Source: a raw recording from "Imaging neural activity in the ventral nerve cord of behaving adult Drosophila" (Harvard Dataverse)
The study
The authors open the dorsal thorax of adult flies and use two-photon microscopy to record neurons of the ventral nerve cord and neck connective while the fly behaves on an air-supported ball.

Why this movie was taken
It is one whole trial of many, collected to assess the functional properties of Moonwalker Ascending Neurons (MANs), which project from the nerve cord to the brain. The adult female expresses GCaMP6s and tdTomato in MANs (VT50660-AD; VT14014-DBD). Left: x-z cross-section of the neck connective; cyan is GCaMP6s (calcium), red is tdTomato (activity-independent), white is both. The line labels a dorsal and a ventral pair, but spots are not individually identified and left/right is unrecorded. Horizontal scale 0.104 µm/px; depth scale unknown. Right: simultaneous infrared side view; yellow is a computed tint marking movement, and black means no video (available 0.8-245.4 s). 300 frames, 0.821 s apart, 0-245.4 s; no air puff detected. Each left frame averages two scans, smoothed, at fixed contrast without added motion correction, so tissue motion remains. The right panel is one snapshot per frame, so steps and walking direction are not resolved.

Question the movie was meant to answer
Does calcium in the labelled axons change over the trial, and does any change relate to the fly's movements?

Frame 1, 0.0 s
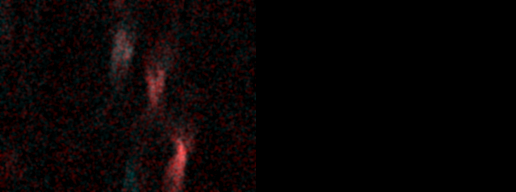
Moonwalker Ascending Neurons carry signals from the ventral nerve cord, where the leg motor circuits lie, up through the neck to the brain. In other work, activating the moonwalker neurons made flies walk backward, with the ascending cells thought to help sustain that state, but activation does not show when MANs fire naturally. When an axon fires, calcium enters through voltage-gated channels and GCaMP6s brightens; the sensor decays over about a second or more, so it reports bouts of activity rather than single spikes. tdTomato ignores calcium, so a GCaMP6s rise without a matching tdTomato rise points to activity, whereas both changing together suggests the axon has moved through the imaging plane.

The axons cross this section of the connective as a few separate profiles, probably stretched in depth by the optics. Two, the middle one and the brightest, deeper one, show mostly tdTomato with little GCaMP6s, consistent with low calcium. The shallowest shows both signals weakly, and a faint deep profile shows mainly GCaMP6s. These differences could reflect expression or depth as much as activity, so one frame gives only a starting level. No axon is clearly in a strong transient, and the fly's behaviour is not yet visible.

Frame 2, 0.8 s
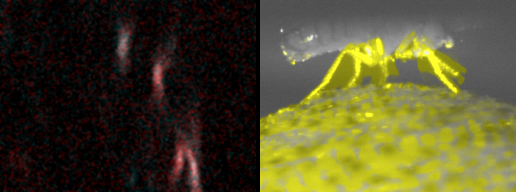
The fly is moving its legs and turning the ball: the movement tint covers several legs and nearly the whole ball surface, while most of the body stays untinted. The leg motor circuits are therefore probably engaged, although one snapshot cannot show whether she walks forward, backward or merely pushes.

The MAN axons are only beginning to respond. The GCaMP6s share grows by about half in the deepest bright axon, a little in the middle one and hardly at all in the shallow one. The deep axon now appears as two diverging limbs. Axons do not branch or reshape like this in under a second. Since each frame averages two scans, the connective probably moved between them, perhaps pulled by the leg and body movements, and one axon was drawn twice. A small calcium rise is likely, but a strong MAN response to this movement is not evident yet.

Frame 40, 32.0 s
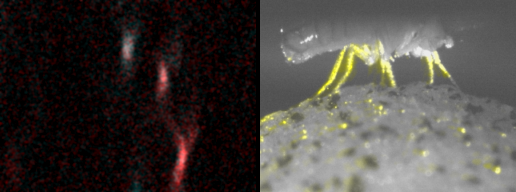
The MANs fire in bouts that follow the fly's movements, and by 32.0 s calcium has returned close to its starting level. She moves until 6.6 s, and GCaMP6s rises strongly in the shallow and middle axons by 2.5 s without a matching tdTomato rise, so tissue motion alone cannot explain it. It drains to a low at 12.3 s as she stands. She moves again from 13.1 to 20.5 s, but calcium recovers only after about two seconds, becoming high by 16.4 s. A third movement bout, from 23.0 to 26.3 s, stops it from falling far.

Calcium is high in a nearly still fly at 21.3 and 27.1 s, but each moment comes within a second of a bout ending, so calcium clearance and sensor decay suffice. At 32.0 s the legs are only starting to move.

The tdTomato-rich deep axon takes part too: its GCaMP6s share at 16.4 s is about five times its low, proportionally as large a rise as in the others. It is not locked to them, though, fading by 23.0 s while they stay high and the faint deep profile is at its strongest.

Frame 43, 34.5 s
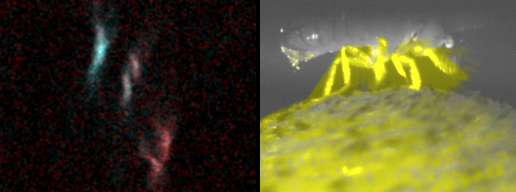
The MAN axons begin a new calcium bout, but only after the fly is already moving vigorously. The legs start at 32.0 s and legs and ball are in strong motion by 32.8 s, while GCaMP6s stays at its low level then and at 33.7 s. By 34.5 s it has nearly doubled relative to tdTomato in both the shallow and the middle axon. GCaMP6s usually responds to strong firing within a few hundred milliseconds, so these axons were probably recruited during the movement, perhaps by motor or sensory feedback or a change in gait, rather than starting it.

The connective also shifts, doubling the middle and deep profiles, but motion alone would not make GCaMP6s outgrow tdTomato. The deep axon still looks mostly tdTomato, because it starts from a much lower GCaMP6s share, yet that share rises by about half in the same step. All three axons are therefore probably recruited together.

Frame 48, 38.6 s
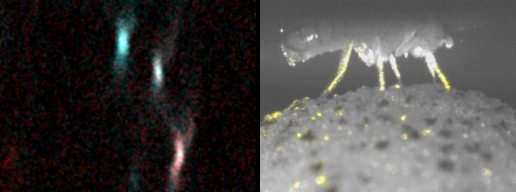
The MAN axons stay active through the vigorous leg movement, and their calcium outlasts it. GCaMP6s builds to a high level by 36.1-36.9 s and remains high at 37.8 s while the legs and ball are still moving. At 38.6 s the fly stands almost still on planted legs, yet the shallow and middle axons remain bright, though already a little lower. Less than a second into the pause, this is probably calcium and sensor decay rather than new firing, though continued firing while standing cannot be excluded. So the bout starts late and outlasts the movement.

The deep axon is recruited as strongly as the others in proportion: by 37.8 s its GCaMP6s share is about three times that before the bout, like theirs, and it also starts to fall at 38.6 s. It looks weaker only because tdTomato dominates it. Tissue shifts split its profile, but both reporters share that distortion. A common drive to the three axons is the simplest reading of this bout.

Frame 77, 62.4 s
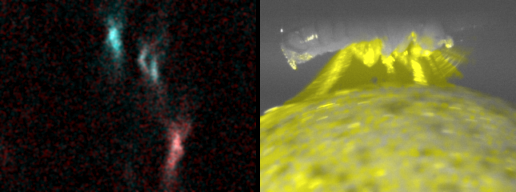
The MAN axons go through further calcium bouts that follow whole-body movement with a delay, while front-leg movement alone does not sustain them. The legs and ball move again from 39.4 to 41.9 s and calcium rebounds, so bright axons at 42.7 s, when the front legs sweep ahead of the head over a nearly still ball, are within a second of that movement. Calcium then falls. Low GCaMP6s at 46.8 s comes only a second after legs and ball restart, so it is another late start: calcium climbs from 47.6 s and is high in all three main axons by 50.9 s.

From 51.7 s the fly stands and again moves her front legs, probably grooming. Calcium declines through 54.2 s to a low at 59.9 s while those movements continue, halving in four to five seconds in the shallow and middle axons but faster in the deep one. The slow fall could hide some weak firing, but grooming movements clearly do not hold the axons active. Legs and ball move from 60.7 s, and calcium is up by 62.4 s.

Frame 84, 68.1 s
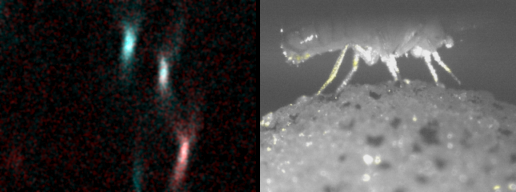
The MAN axons hold raised calcium through about five seconds of sustained leg and ball movement, reaching nearly the level seen near 37 s by 66.5-67.3 s. GCaMP6s dips briefly around 64.0 s in both the shallow and the middle axon, then recovers while the legs still move. Firing may therefore vary within a movement bout, perhaps with changes in gait or speed that these snapshots cannot resolve, although a one-frame dip is also close to what tissue motion could produce.

The deep axon is clearly recruited too. From its resting level at 60.7 s its GCaMP6s share climbs about fivefold by 64.8 s and holds there, missing the dip in the other two; it looks mostly tdTomato only because it starts so low.

By 68.1 s the fly has stopped abruptly on planted legs, yet all three remain bright. Less than a second into the pause, calcium and sensor decay can explain this. Their sharper profiles probably also reflect a steadier connective. The faint, deep GCaMP6s-rich profile is more visible from 67.3 s, through activity or a shift into the plane.

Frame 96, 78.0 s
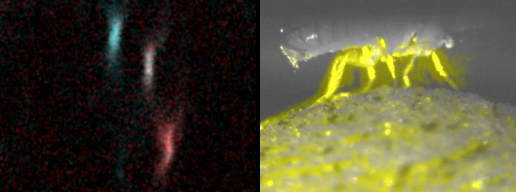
The MANs fall quiet as the fly stands, then are recruited again after she resumes moving. With the ball unturned and most feet planted through 74.7 s, GCaMP6s fades over about six seconds: partly by 69.8 s, strongly by 71.4-72.2 s, and to its low by 74.7 s, when the shallow and middle axons are mostly tdTomato. The deep axon falls back to its resting share fastest, halving in under two seconds. Since tdTomato persists, calcium has fallen rather than the axons leaving the plane. Firing probably stopped or tapered at the pause, and calcium clearance plus sensor decay drew out the tail.

The legs move from 75.5 s, and at 76.3 s legs and ball move vigorously while calcium has barely risen; by 78.0 s GCaMP6s is clearly up in the shallow and middle axons and rising in the deep one. This repeats the late start of 34.5 s, arguing for feedback or a particular movement state over initiation. The connective itself shifts as soon as the legs move, so the delay is not a mismatch between the two recordings.

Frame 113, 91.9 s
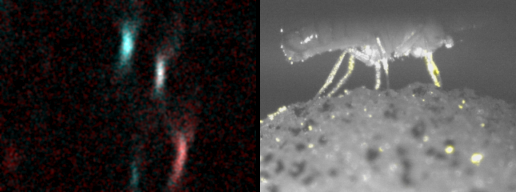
The MANs complete another cycle: they fall quiet while the fly stands, then are recruited again after she starts moving. At 80.4 s she has just become still, yet calcium is high in the shallow and middle axons. By 82.9 s GCaMP6s is fading, fastest in the deep axon, and by 85.4 s all three are low although legs and ball have just begun to move. GCaMP6s partly recovers at 87.0 s in vigorous movement and is strong by 89.5 s. At 91.9 s it remains high with the fly nearly still, but she has only just stopped.

Yet another late start makes initiation of movement by these axons less likely and favours drive from ongoing leg motor circuits or sensory feedback, which probably informs the brain about her movement state.

The deep axon and faint deep profile lose and regain GCaMP6s share on roughly the same schedule. All four profiles therefore probably share some input here, with differences in brightness reflecting expression, depth or recruitment strength. The deep axon's rise is smaller than the others' this time, reaching about four times its resting share against about six in theirs.

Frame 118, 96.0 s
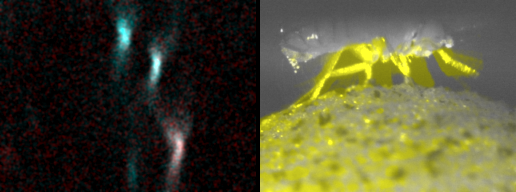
The MANs lose calcium from the previous bout even as the fly resumes moving, and are recruited again about one and a half seconds later. She pauses for only about a second; her legs are moving by 92.7 s and the ball is turning fast by 93.6 s. Yet GCaMP6s keeps falling in the shallow and middle axons until 93.6 s, and in the deep axon until 94.4 s. Tissue motion smears the profiles, but it would not selectively lower the GCaMP6s share. The upper axons turn upward by 94.4 s and are strong by 96.0 s, when the deep axon has nearly tripled from its low and the faint deep profile reappears. All four rise together, supporting a shared drive in this bout.

The lag exceeds the sensor's rise time, and it matches the delays at earlier movement onsets. These axons may need drive that builds over steps, or a particular gait or load; these snapshots cannot distinguish these. The early fall also suggests that the high calcium at 91.9 s was largely a decaying tail.

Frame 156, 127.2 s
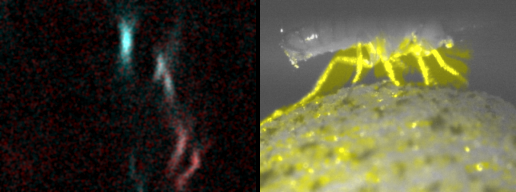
The MANs go through a full calcium cycle, then hold activity through their longest spell of movement so far. The fly stands from 98.5 to 105.0 s and GCaMP6s drains to resting levels in all three main axons. Legs and ball start at 105.9 s; low calcium on the fast ball at 106.7 s is the usual late start, since it is rising by 107.5 s and strong in the upper axons by 108.3 s.

As she keeps moving, calcium stays high for about ten seconds. The deep axon joins by 111.6 s and near 113-115 s reaches about seven times its resting share, proportionally as strong as the others. Calcium then sags in all three by 121.5-122.3 s although the legs still move vigorously, so sustained movement does not guarantee full activity; adaptation or a change of gait are possible reasons. She stops at 123.1 s, starts again at 124.7 s, and by 127.2 s all three have recovered together, each about doubling or more. Tissue motion splits the deep profile then, but its GCaMP6s share rises with the rest.

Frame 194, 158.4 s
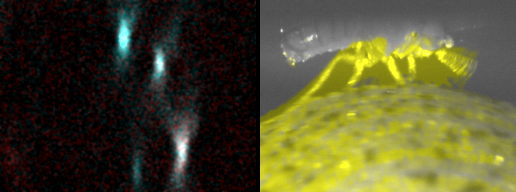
The deep MAN axon separates clearly from the shallower two, which lose calcium during sustained movement. From 128.8 to about 131 s the fly stands and moves only her front legs below the head, and calcium falls in all axons, again showing that grooming-like movements do not hold them active. She moves almost without pause from 133.8 to 151.8 s. By 137.9 s the shallow and middle axons are strongly active while the deep one stays low. They then decline to near rest by 147.7 s with legs and ball still moving, while the deep axon more than doubles its GCaMP6s share between 143.6 and 146.1 s and holds it. By 151.8-152.7 s the upper axons rise again, and by 158.4 s, with the ball turning fast, all three are strongly recruited.

Stepping alone is therefore insufficient to keep the upper axons active. In other recordings MANs followed pushing of the ball and backward walking more than forward walking (PMC10076225), so a change of gait or direction may be responsible. Opposite changes in two reporters sharing the same tissue motion, and a rise rather than a slow decay, argue for partly separate drive to the deep axon.

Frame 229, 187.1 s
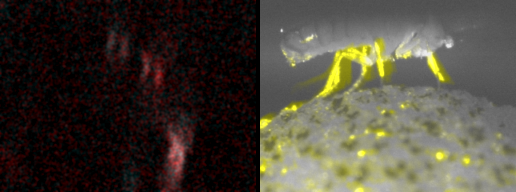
The MANs complete another bout, fall to one of their quietest states as the fly stands, and then the deep axon is recruited first. She stops at 160.0 s; by 163.3 s the upper axons are low while the deep one, starting from a higher level, still keeps a raised share. Movement restarts at 167.4 s. GCaMP6s is low in the upper axons at 168.3 s and rises about three seconds after onset, with all three strong by 172.4 s.

She stands from 173.2 to 183.0 s. Calcium falls at the same rate in all three axons, halving in about 2.5 s, and reaches its floor after seven to eight seconds, making persistent firing during rest unlikely.

Legs and ball move strongly from 183.8 s. The shallow and middle axons stay at their floor through 186.3 s and are at most slightly up at 187.1 s, but the deep axon roughly quadruples its GCaMP6s share by 186.3 s. Starting from full rest, it rises well before the others, which slower decay cannot explain. The deep axon therefore probably has its own drive, with a lower threshold or a different preferred movement.

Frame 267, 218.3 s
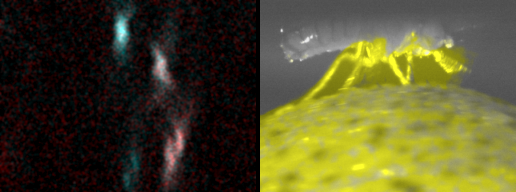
The upper MAN axons follow movement with their usual delay, while the deep axon increasingly goes its own way. GCaMP6s jumps in the shallow and middle axons at 187.9 s, just as the fly stops, then fades as she stands to 192.0 s. Two to three seconds of leg and ball movement from 192.9 s bring no new rise, so a brief bout may end before these axons are recruited. From 195.3 to 200.3 s the front legs move ahead of a standing fly, probably grooming, and by 197.8-199.4 s all three axons sink to rest.

Movement resumes at 202.7 s with calcium still low; the upper axons are strong by 205.2-206.0 s and the deep one by 207.6 s. The ball is nearly still at 211.7-212.6 s and the upper axons sag, reaching their low at 213.4 s as she restarts and recovering by 215.0 s, a typical late start. The deep axon instead stays high through that pause, peaks at 213.4 s and declines to 218.3 s while she moves. Since tdTomato does not make the same excursion, partly separate drive is the likelier reason, though a neighbouring process shifting into the plane cannot be fully excluded.

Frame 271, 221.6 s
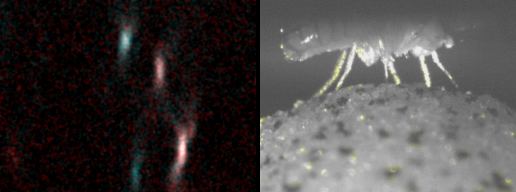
The shallow and middle MAN axons begin to lose calcium before the fly stops, rather than only afterwards. At 219.1 s legs and ball are in strong motion and GCaMP6s is high in the shallow axon. Through 220.0 and 220.8 s, with the ball still turning but probably slowing, the middle axon turns more tdTomato-rich and the shallow one dims. By 221.6 s she stands on planted legs, with the middle axon mostly tdTomato and the shallow one keeping only a moderate GCaMP6s share, about three-quarters of that at 219.1 s.

Because GCaMP6s decays slowly, firing probably tapered before the halt, perhaps as stepping drive or leg feedback weakened; a decline unrelated to slowing is also possible. The deep axon does not taper with them. Its GCaMP6s share stays at four to five times its resting level throughout and is slightly higher at the stop, so it remains active or slowly draining from its earlier peak even though tdTomato dominates its appearance. Strong calcium just after a stop, as at 38.6 and 68.1 s, is therefore not a fixed feature of stopping in every axon.

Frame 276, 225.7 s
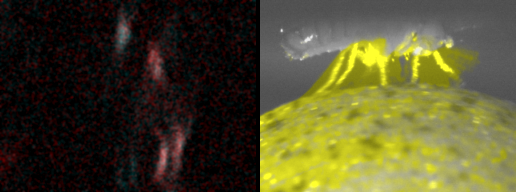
The shallow and middle MAN axons stay largely unrecruited through about four seconds of renewed leg movement, while calcium left from the earlier bout drains away. The fly is moving vigorously again by 222.4 s and the ball is turning fast by 223.2 s, yet the shallow axon's GCaMP6s share falls until 224.9 s, when tdTomato slightly dominates. The middle axon stays tdTomato-rich. A decline over two to three seconds fits calcium clearance and sensor decay with little new firing. The shallow axon is at most slightly up by 225.7 s, possibly the beginning of another late start.

This outlasts the lag near 94 s, so recruitment probably does not follow a fixed delay after stepping begins. The ball slows at 224.9 s although some legs still move, so interrupted stepping may have kept drive from building; a gait that recruits these axons poorly is equally possible.

The deep axon differs again. It splits with tissue motion, but its GCaMP6s share holds at about four times its resting level while the upper axons fall to under two, and the faint deep profile also stays visible. Some activity thus continues among these axons during the same movement.

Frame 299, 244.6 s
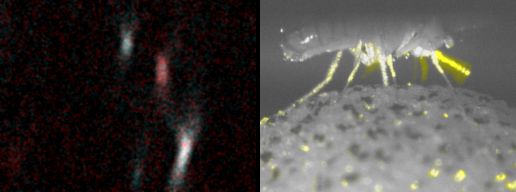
The MANs fall to one of their quietest states while the fly stands, then are recruited in sequence as she moves again. After a small rise in the upper axons at 226.5-227.3 s she stops from 228.2 s, and by 232.3-234.7 s the shallow, middle and deep axons are mostly tdTomato and the faint deep profile nearly vanishes. Slight leg movement at 234.7 s changes nothing yet.

Legs and ball move vigorously from 235.5 s. The deep axon responds first, more than tripling its GCaMP6s share by 236.4 s while the upper axons stay at rest. Between 237.2 and 238.0 s the shallow and middle axons rise about fourfold, overtaking it. The deep axon rises a second time at 241.3 s, to about seven times its resting share, and keeps it to 244.6 s, while the upper axons decline from 239.6 s although the legs and ball move hard until 243.7 s. By 244.6 s the ball is nearly still and a front leg moves.

Slower decay could explain neither of the deep axon's rises, so partly separate drive, perhaps tied to gait or turning, is likelier. Sustained movement again fails to hold the upper axons active.

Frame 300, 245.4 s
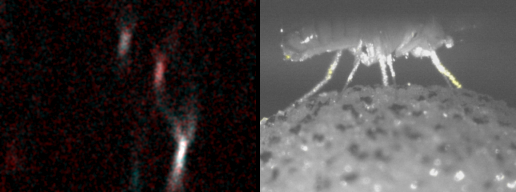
The upper MAN axons end the trial winding down as the fly settles: she has lowered the front leg raised at 244.6 s onto the ball, while her other feet and the ball hardly move. The shallow axon's GCaMP6s share drops by about a third, so tdTomato now tints it, and the middle axon stays mostly tdTomato. This fits calcium clearance and sensor decay after firing tapered, as in earlier pauses, and continues a decline that began while she was still moving.

The deep axon and the faint deep profile keep their GCaMP6s. Less than a second into standing, residual calcium from their later rise could explain this, so it does not show firing at rest. The deep axon looks forked at its shallow end although the fly is almost still; lowering the leg may have shifted the connective between averaged scans, or a neighbouring process may lie there. The recording stops before showing whether these axons also fall quiet.

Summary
Moonwalker Ascending Neurons carry signals from the nerve cord, home of the leg motor circuits, to the brain. Here their axons fired in repeated bouts, seen as GCaMP6s rising without tdTomato. The shallow and middle axons rose and fell almost identically, reaching similar peaks near 5.7, 36, 50, 96 and 113 s. Calcium usually rose about one and a half to two and a half seconds after movement began (32.8-34.5, 75.5-78.0 s) and, after most stops, halved in about two to four seconds (68.1-74.7 s). It reached its floor in long pauses (182.2, 232.3 s), so these axons probably fire little at rest. The deep axon looks tdTomato-rich because its GCaMP6s share starts low, but it rose in similar proportion in many early bouts (37.8, 96.0, 113.3 s). Later it diverged, rising while the others fell (147.7, 241.3 s) or before they rose (186.3, 236.4 s). The likeliest account is that ongoing motor drive or leg feedback recruits MANs, which inform the brain about movement state, with partly separate input to the deep axon.

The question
The movie largely answers it. Calcium clearly changes: all three main axons are GCaMP6s-rich at 96.0 and 113.3 s and mostly tdTomato at 74.7, 182.2 and 232.3 s. tdTomato persists at these lows, so tissue motion alone cannot explain them. Calcium follows movement with a delay. Low calcium at 46.8, 76.3 and 106.7 s is the first second or so of a movement bout, and high calcium in a still fly at 38.6 and 91.9 s comes within a second of stopping. The real exceptions come later: the upper axons decline or stay low during vigorous movement at 140-151, 222-225 and 241-244 s. In other recordings MANs followed ball pushing and backward walking more strongly than forward walking (PMC10076225), which could explain this, but walking direction is unresolved here, and timing cannot prove cause.

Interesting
1. MAN calcium lags movement onset by about one and a half to two and a half seconds in most bouts, and by up to about four at 183.8 s. The connective starts to shift as soon as the legs move, so the two recordings are in step. Drive may accumulate, or an effective gait may appear late. I am confident of the lag, not of its cause. Fast imaging with leg and ball tracking, plus silencing leg proprioceptors, would test it.

2. The deep axon follows its own course in the second half: high at 147.7 s with the others low, first to rise at 186.3 and 236.4 s, and high through the pause at 212 s. Dorsal and ventral pairs might carry different signals, such as turning. My confidence in the separation is fairly high, and low for its meaning, since the profiles are not identified. Motion-corrected ratios, lines labelling single pairs and ball rotation records would test it.

3. Front-leg movement on a standing fly, probably grooming, was accompanied by falling or resting calcium in all three longer episodes (51.7-59, 128.8-131 and 195-200 s). MANs probably favour whole-body movement over grooming. My confidence is moderate, because each episode began with calcium left from earlier movement. Many scored grooming bouts, each preceded by a long rest, would test it.

